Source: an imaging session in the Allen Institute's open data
# Minutes after an hour of 40 Hz flicker, visual cortex has not gone back to where it started

When a light that had been flickering for an hour went out, about one neuron in eleven in this mouse's visual cortex switched on and stayed on. Most of these cells had been neither driven nor suppressed when the flicker began. About one neuron in five dropped below its usual activity at the same moment. Both changes took at most a few seconds, and both were still in place six and a half minutes later, when the recording ended. The cortex was then about as far from its starting pattern as it had ever been during the flicker.

The population average shows almost none of this. Apart from brief bursts, it stayed within about 2% of baseline before, during and after the light. What mainly changed was which neurons carried the activity.

## The circuit and the experiment

Primary visual cortex receives the retina's signals through the thalamus. They arrive mainly in layer 4 and pass up to layers 2 and 3, where excitatory pyramidal cells and a minority of inhibitory cells are densely interconnected. Above them, layer 1 holds the tips of pyramidal dendrites and a sparse set of neurons, nearly all inhibitory.

An hour of light flickering at 40 Hz has been proposed as a treatment for Alzheimer's disease, on the disputed idea that it imposes a beneficial gamma rhythm on the brain. Electrical recordings in mice show that the thalamus follows this rhythm well, that locking weakens at each cortical stage, and that fast-spiking inhibitory cells follow it best (Schneider and colleagues, Cell Reports, 2023). Calcium imaging is too slow to test such locking well. It can show which cells become more or less active, and for how long.

The mouse was an eight-month-old female, head-fixed on a running disc. Her excitatory and inhibitory neurons both made the calcium indicator jGCaMP8s, confined to cell bodies. The recording covers 2,843 neurons in a column 400 µm wide, at eight depths from 40 to 320 µm, each sampled 9.5 times a second. Ten minutes of baseline were followed by 60 minutes of flicker and six and a half minutes without it.

The flicker is missing from the stimulus log and is known from light that leaked into the microscope. That light was a square wave at 40.0 Hz, on for half of each cycle, and it lasted 3,600 seconds. The leak alone would mimic a 12% brightening of a typical cell, and all numbers here have it removed. The log instead lists film clips, but the neurons gave no sign of seeing them. Their activity did not recur across 20 showings of one film during the flicker (mean correlation −0.01), and clip changes outside the flicker evoked nothing. The screen's timing sensor kept responding, so the screen was probably on but hidden from the mouse.

Response sizes below are percentages of a cell's baseline brightness. They are mostly averages over minutes, so a value of 10% can stand for many large, brief calcium transients. A cell counts as changed if it shifted reliably and by more than 5%.

## Flicker exchanges one set of active neurons for another

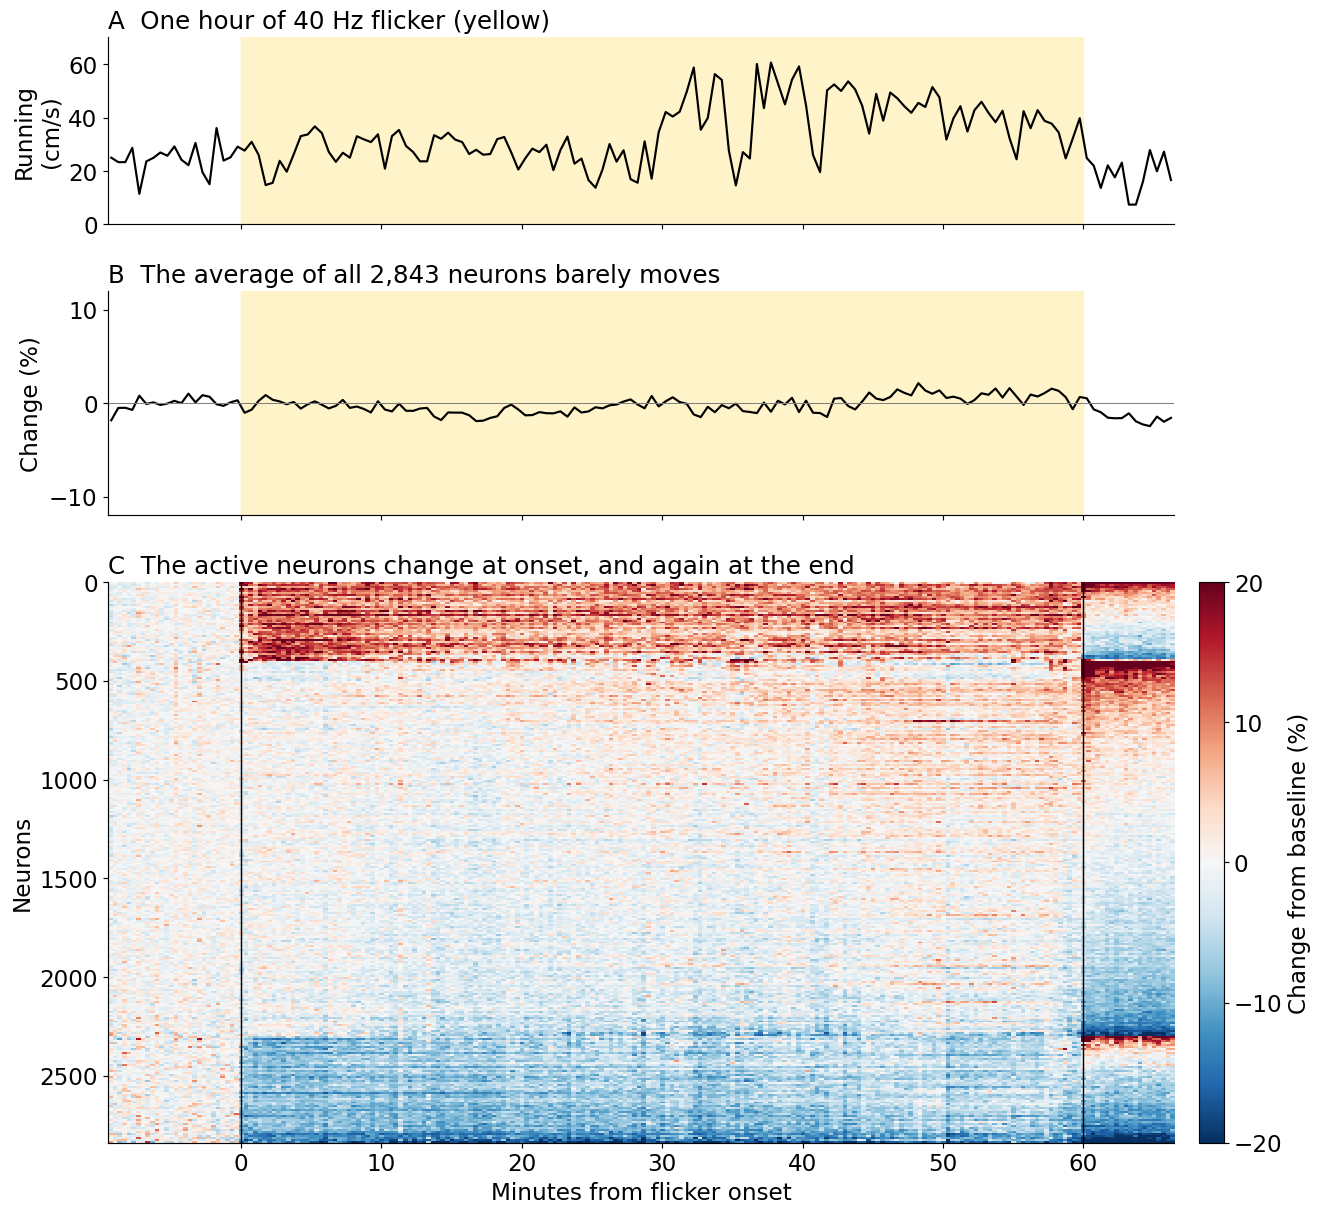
In the bottom panel each row averages ten neurons, grouped by their response to flicker and then ordered by what they did afterwards. The ordering comes from different stretches of time than those displayed.

The population met the light with a burst that peaked at 10% after about 0.4 seconds and was over in a second. Then it split. During the first ten minutes, 382 neurons (13%) were driven, by 12% on average, and 530 (19%) were suppressed, by 9%. Almost none changed by the same standard between the two halves of the baseline. In brightness, the gains and losses cancelled: over the whole hour, the average neuron sat 0.2% below baseline.

Suppression fell mostly on cells that had been busy. It reached 44% of the most active fifth of neurons and only 4% of the quietest fifth, partly because a quiet cell has little to lose. Driven cells came about equally from all levels of prior activity. The typical neuron became calmer, its calcium fluctuations shrinking by a quarter in the first ten minutes, while a minority became much more active.

The mouse ran a great deal: 74% of the time before the flicker, 92% during it and 67% afterwards. But each cell's flicker response was almost identical when compared at equal running speeds (correlation 0.99 across cells).

The likely mechanism is the usual balance of cortex. Cells that receive extra thalamic drive recruit inhibitory neurons, which hold down the rest. Fast flicker may tilt this further by favouring fast-spiking cells, although this recording cannot tell which neurons those are.

## The response keeps changing through the hour

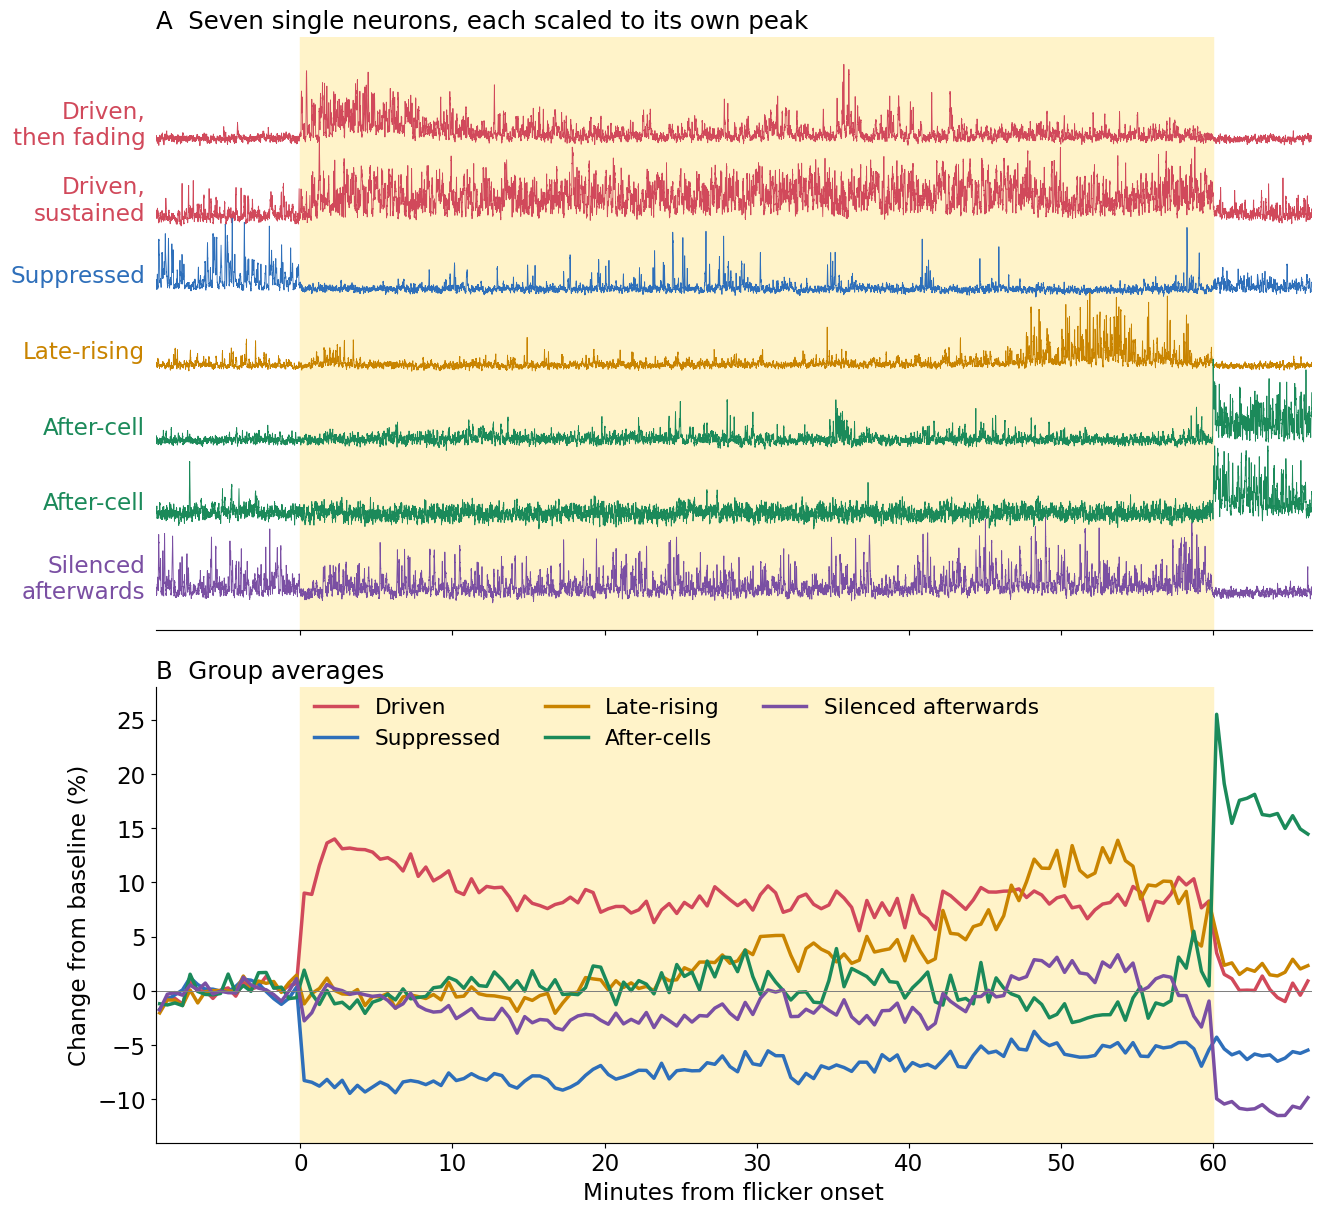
The single cells in the upper panel are clear examples, picked to show the range. The group averages beneath them come from stretches of time that were not used to choose the members.

Driven cells did not simply start high and tire. After their opening burst they sagged to 7% between 10 and 40 seconds, climbed to 13.5% at two to three minutes, and settled near 8% by twenty minutes. They held that level to the end, and 58% of them still counted as driven in the last ten minutes. The climb reflects slow starters. Of the 94 cells that rose by more than 15%, about 30% had reached less than a quarter of their later level during the early sag, while 35% were already near full strength. Suppressed cells, by contrast, were down within two seconds and eased only gradually, from −9% to −5.5%.

Another 287 neurons (10%) joined late. They were at baseline for the first twenty minutes, 4% above it between 30 and 40 minutes, and 10% above it in the last ten. Most (78%) also had stronger transients than at baseline, so they were not just slowly brightening. After the light ended they averaged 2%.

The mouse sped up at about the half hour, from roughly 27 to 44 cm/s. The late cells peaked about twenty minutes after that, and their rise remained at matched speeds. They had lost half of that peak before the light ended, which a steadily accumulating effect of flicker would not predict.

The early sag and climb could come from the pupil and retina adjusting to the light. The late recruitment is harder to assign. A slow change in arousal, or in how far the eye was open, would explain it as well as plasticity would.

## The end of the light starts a third state

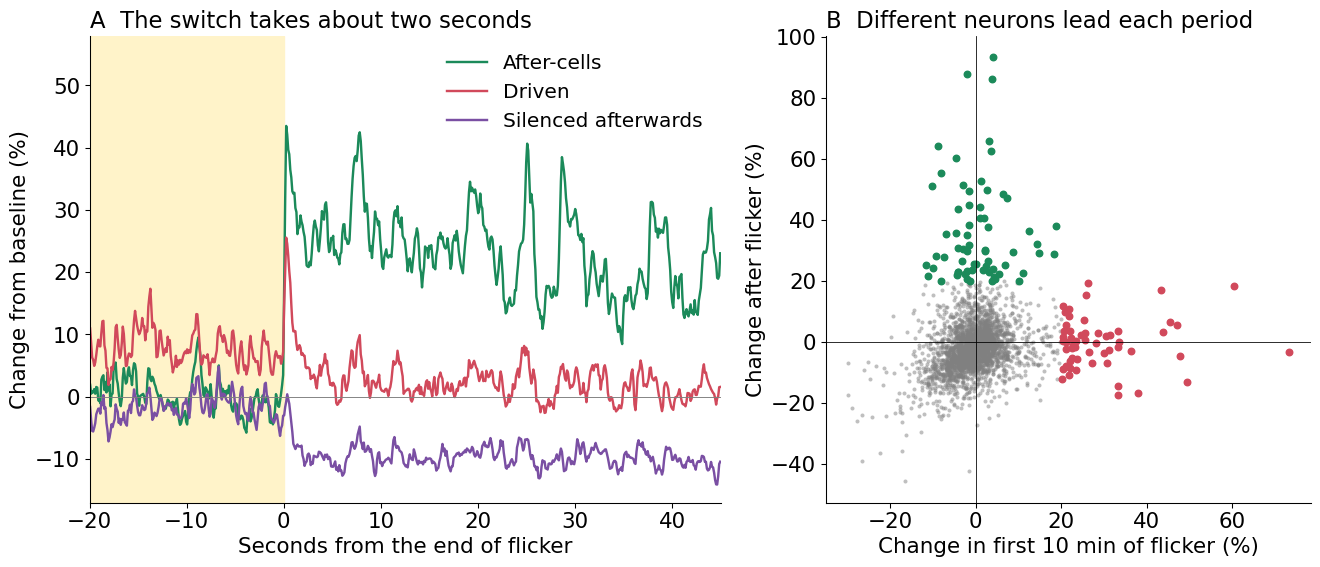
The end of the flicker brought another one-second population burst, peaking at 12%. Driven cells took part in it, then on average subsided to baseline within about a minute. Other neurons did the opposite.

In all, 259 neurons (9%), called after-cells here, rose above both their baseline and their late-flicker level. As a group they leapt to about 45% within a quarter of a second. They averaged 25% over the first half minute and 17% over the whole period, and were still at 15% in the final 90 seconds. The three most extreme, at depths of 80 to 160 µm, averaged 86 to 93% above baseline. That rivals the strongest responses during the flicker itself, 88 and 106% over an equally long stretch around minute 51.

Meanwhile 544 neurons (19%, or 15 to 24% depending on how background glow is removed) dropped below both earlier levels. These silenced cells had averaged close to baseline through the flicker. They fell to about −10% within two or three seconds and showed no recovery.

One way to size the whole change is the root-mean-square shift from baseline across all neurons, with noise discounted. It was 2% between halves of the baseline, 7% in early flicker, 9% at the flicker's peak around minute 51 and 10% afterwards.

These were changes in calcium transients, which a shift of focus would not readily produce. Transient power at least doubled in 77% of after-cells and at least halved in 80% of the silenced cells. The focal planes moved by no more than 1.5 µm over the session. The mouse halved her speed after the light, but the two groups kept their new levels, +15% and −9%, when only moments of standing still were compared.

Slow change alone could pass for some of this. Late in the hour, when the late cells were rising, an arbitrary moment could yield nearly as many apparent after-cells. The real ending stands out in size and speed. It lifted 54 neurons by more than 20% above both earlier levels, against at most 19 at any moment tested within the flicker. It also produced the largest minute-to-minute change of pattern in the session, four times the usual size.

## The after-state is mostly neither an echo nor a rebound

Two simple accounts make clear predictions. If the circuit kept reverberating, driven cells should stay on. Only 22% of them were above baseline afterwards, against 16% of the cells that early flicker had left unchanged, and 25% fell below it. If inhibition were released, suppressed cells should overshoot, and only 9% did. After-cells made up 8 to 9% of all three groups. The right-hand panel above shows the result: strong responders to the flicker and to its aftermath lie along separate arms. Across all cells, the two changes from baseline correlated at only about 0.2.

Suppressed cells recovered only in part. Their calcium fluctuations, halved in early flicker, were back to about 70% of baseline afterwards. Their brightness stayed 6% down, and 62% still counted as suppressed. But so did 38% of equally busy cells that early flicker had not suppressed, so only some of this shortfall is specific to them.

My best guess is that the third state begins in the eye. Retinal ganglion cells are known to change their maintained firing with ambient light (Milosavljevic and colleagues, PNAS, 2018), and the retina needs many minutes to regain sensitivity after long exposure. The same surroundings would therefore send a different pattern of input to cortex before and after the hour, something like a lasting afterimage. That would explain an immediate switch followed by a very slow decay.

A cortical contribution is also possible. Flicker at 40 Hz is reported to raise adenosine, which generally damps synaptic transmission, in visual cortex for up to three hours (Zhou and colleagues, Cell Research, 2024). That might help keep suppressed cells down. It would not by itself explain neurons that switch on in a quarter of a second.

The three most extreme after-cells did not need the flicker to end. Around minute 35 the mouse slowed from 51 to 18 cm/s, the population pattern shifted almost as much as at flicker onset, and these three rose to 30 to 64%. They also rose during slowdowns near minutes 28 and 41. The population as a whole did not enter the after-state (pattern correlation 0.1 at minute 35). The mouse may have been squinting or grooming and so shading her eye, but no eye video was available.

## A small layer 1 ensemble is strongly driven

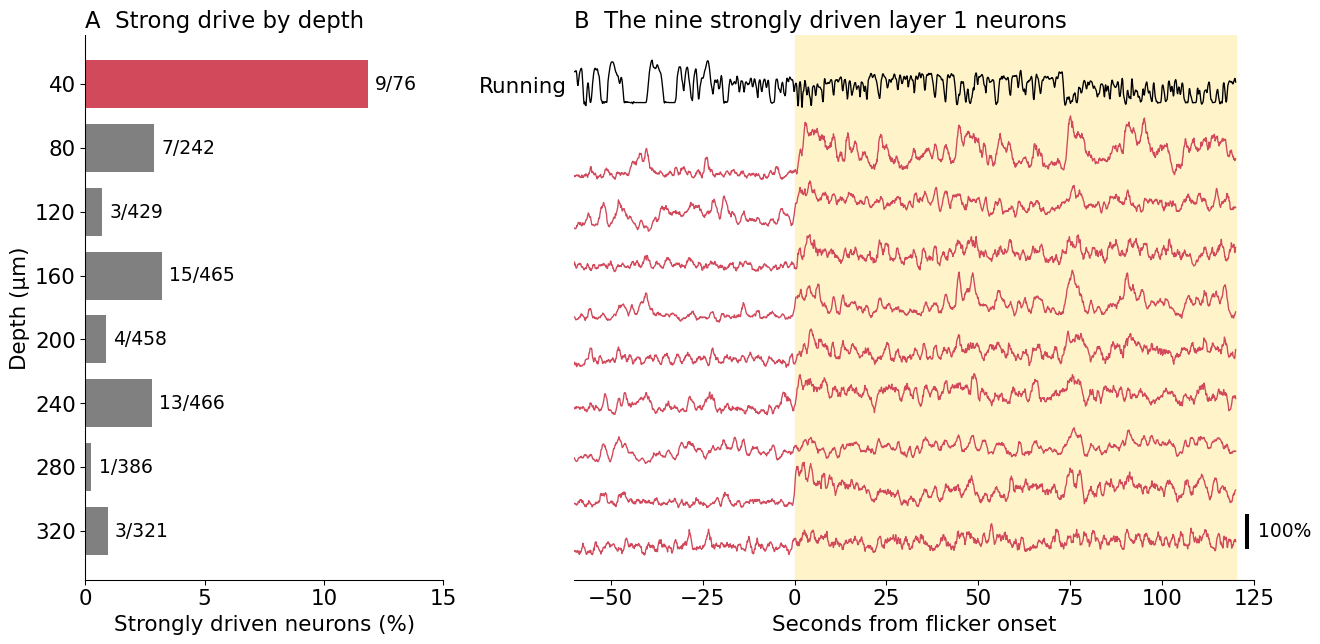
A neuron's chance of a strong response was highest at the very top of the cortex. At 40 µm, 9 of 76 neurons (12%) rose by more than 20% in the first ten minutes of flicker. Only 46 of 2,767 deeper neurons (1.7%) did so. The excess held with other cut-offs and, more weakly, away from the edges of the image (8% against 1.8%). Layer 1 was not excited as a whole, since 17% of its cells were suppressed.

The nine fluctuated together, although they lay a median of 266 µm apart. Their moment-to-moment activity correlated at 0.31 during early flicker, against 0.02 among the other layer 1 cells. They were already coupled before the light came on, at 0.24, so flicker recruited an ensemble that existed beforehand. They averaged 31% above baseline in the first ten minutes, 15% in mid-hour and 27% in the last ten minutes. Afterwards they returned to 1%.

These cells were most active when the mouse slowed or paused. All nine correlated negatively with running speed during early flicker (median −0.38), whereas the other layer 1 cells and the strongly driven deeper cells centred on zero. Running explained only part of their coupling, which stayed at 0.20 with speed accounted for.

Their depth makes them very probably inhibitory. Other work has found that one subtype of putative neurogliaform cell, a class common in layer 1, fires more in stationary, synchronized states while a close relative prefers running (Bugeon and colleagues, Nature, 2022). The nine could be of the first kind, sharing an input or joined by electrical synapses. That identity is a guess from a handful of cells. If it is right, flicker supplies an hour of extra inhibition to pyramidal dendrites, which fades once the light ends.

## The groups are largely intermingled, and the network does not become more synchronous

The driven, suppressed and after-cell groups were each found at every depth, mixed almost at random. Among neighbours within 50 µm of a driven cell, 14% were also driven, against 15% expected by chance. For after-cells the figures were 12% and 10%. Suppressed cells clustered slightly, at 25% against 21%, and late cells more, at 15% against 10%. Local changes in blood volume might also produce such patches. Position in this small column says little about a neuron's fate, which probably depends more on its type and connections.

On a half-second timescale, the average pair of neurons correlated at 0.008 before the flicker, 0.007 to 0.008 during it and 0.008 afterwards, with running accounted for. In every period, pairs 15 to 30 µm apart correlated at about 0.02 and pairs more than 240 µm apart at 0.008, though light shared between close neighbours may add to the difference. Beneath these steady averages, neurons changed partners. With noise discounted, the pattern of which pairs fluctuated together matched the baseline pattern at a correlation of only about 0.4, both in early flicker and afterwards.

No single neuron showed a detectable 40 Hz ripple that grew with its activity. Given the slowness of calcium signals, none of this excludes spikes locked to the flicker.

## Running speaks to partly different cells in each state

Running did not raise activity overall. Before the flicker, 18% of neurons were more active at higher speeds and 24% less active. The shares were similar during early flicker (14% and 22%) and afterwards (12% and 24%). This mouse's stops were mostly brief pauses, so the comparison is probably between two alert conditions.

The individual preferences were less stable than these totals. Within one period, the cells' relations to running were highly repeatable, with correlations of 0.82 to 0.87. Between baseline and early flicker the correlation fell to 0.45, and of 535 neurons reliably tied to running in both, 17% reversed sign. Between baseline and the after-state it was 0.49. Elapsed time could explain much of that last change, since preferences also drifted under constant flicker, to 0.58 between its first and last ten minutes.

Dependence on lighting is known for somatostatin interneurons, which running excites in front of a grey screen and mildly suppresses in darkness (Dipoppa and colleagues, Neuron, 2018). Probably the running signal acts through whichever excitatory and inhibitory cells are active at the time, so exchanging those cells changes its effect.

## What one session can say

This is one mouse, one onset and one ending. There was no steady light or other frequency for comparison, so nothing here can be credited to 40 Hz as opposed to an hour of added light. Nor was there an hour without flicker to show how far activity drifts unprompted. The microscope detected no lasting step in background light at either transition, but the lighting at the eye was not recorded. How long the third state lasts is unknown.

Within those limits, the upper layers of this cortex favoured different neurons before, during and after the light. Their average brightness barely moved, although their calcium fluctuations were on average a tenth smaller during and after the hour. The minutes after the flicker were a distinct condition, led by neurons that the flicker itself had mostly passed over.

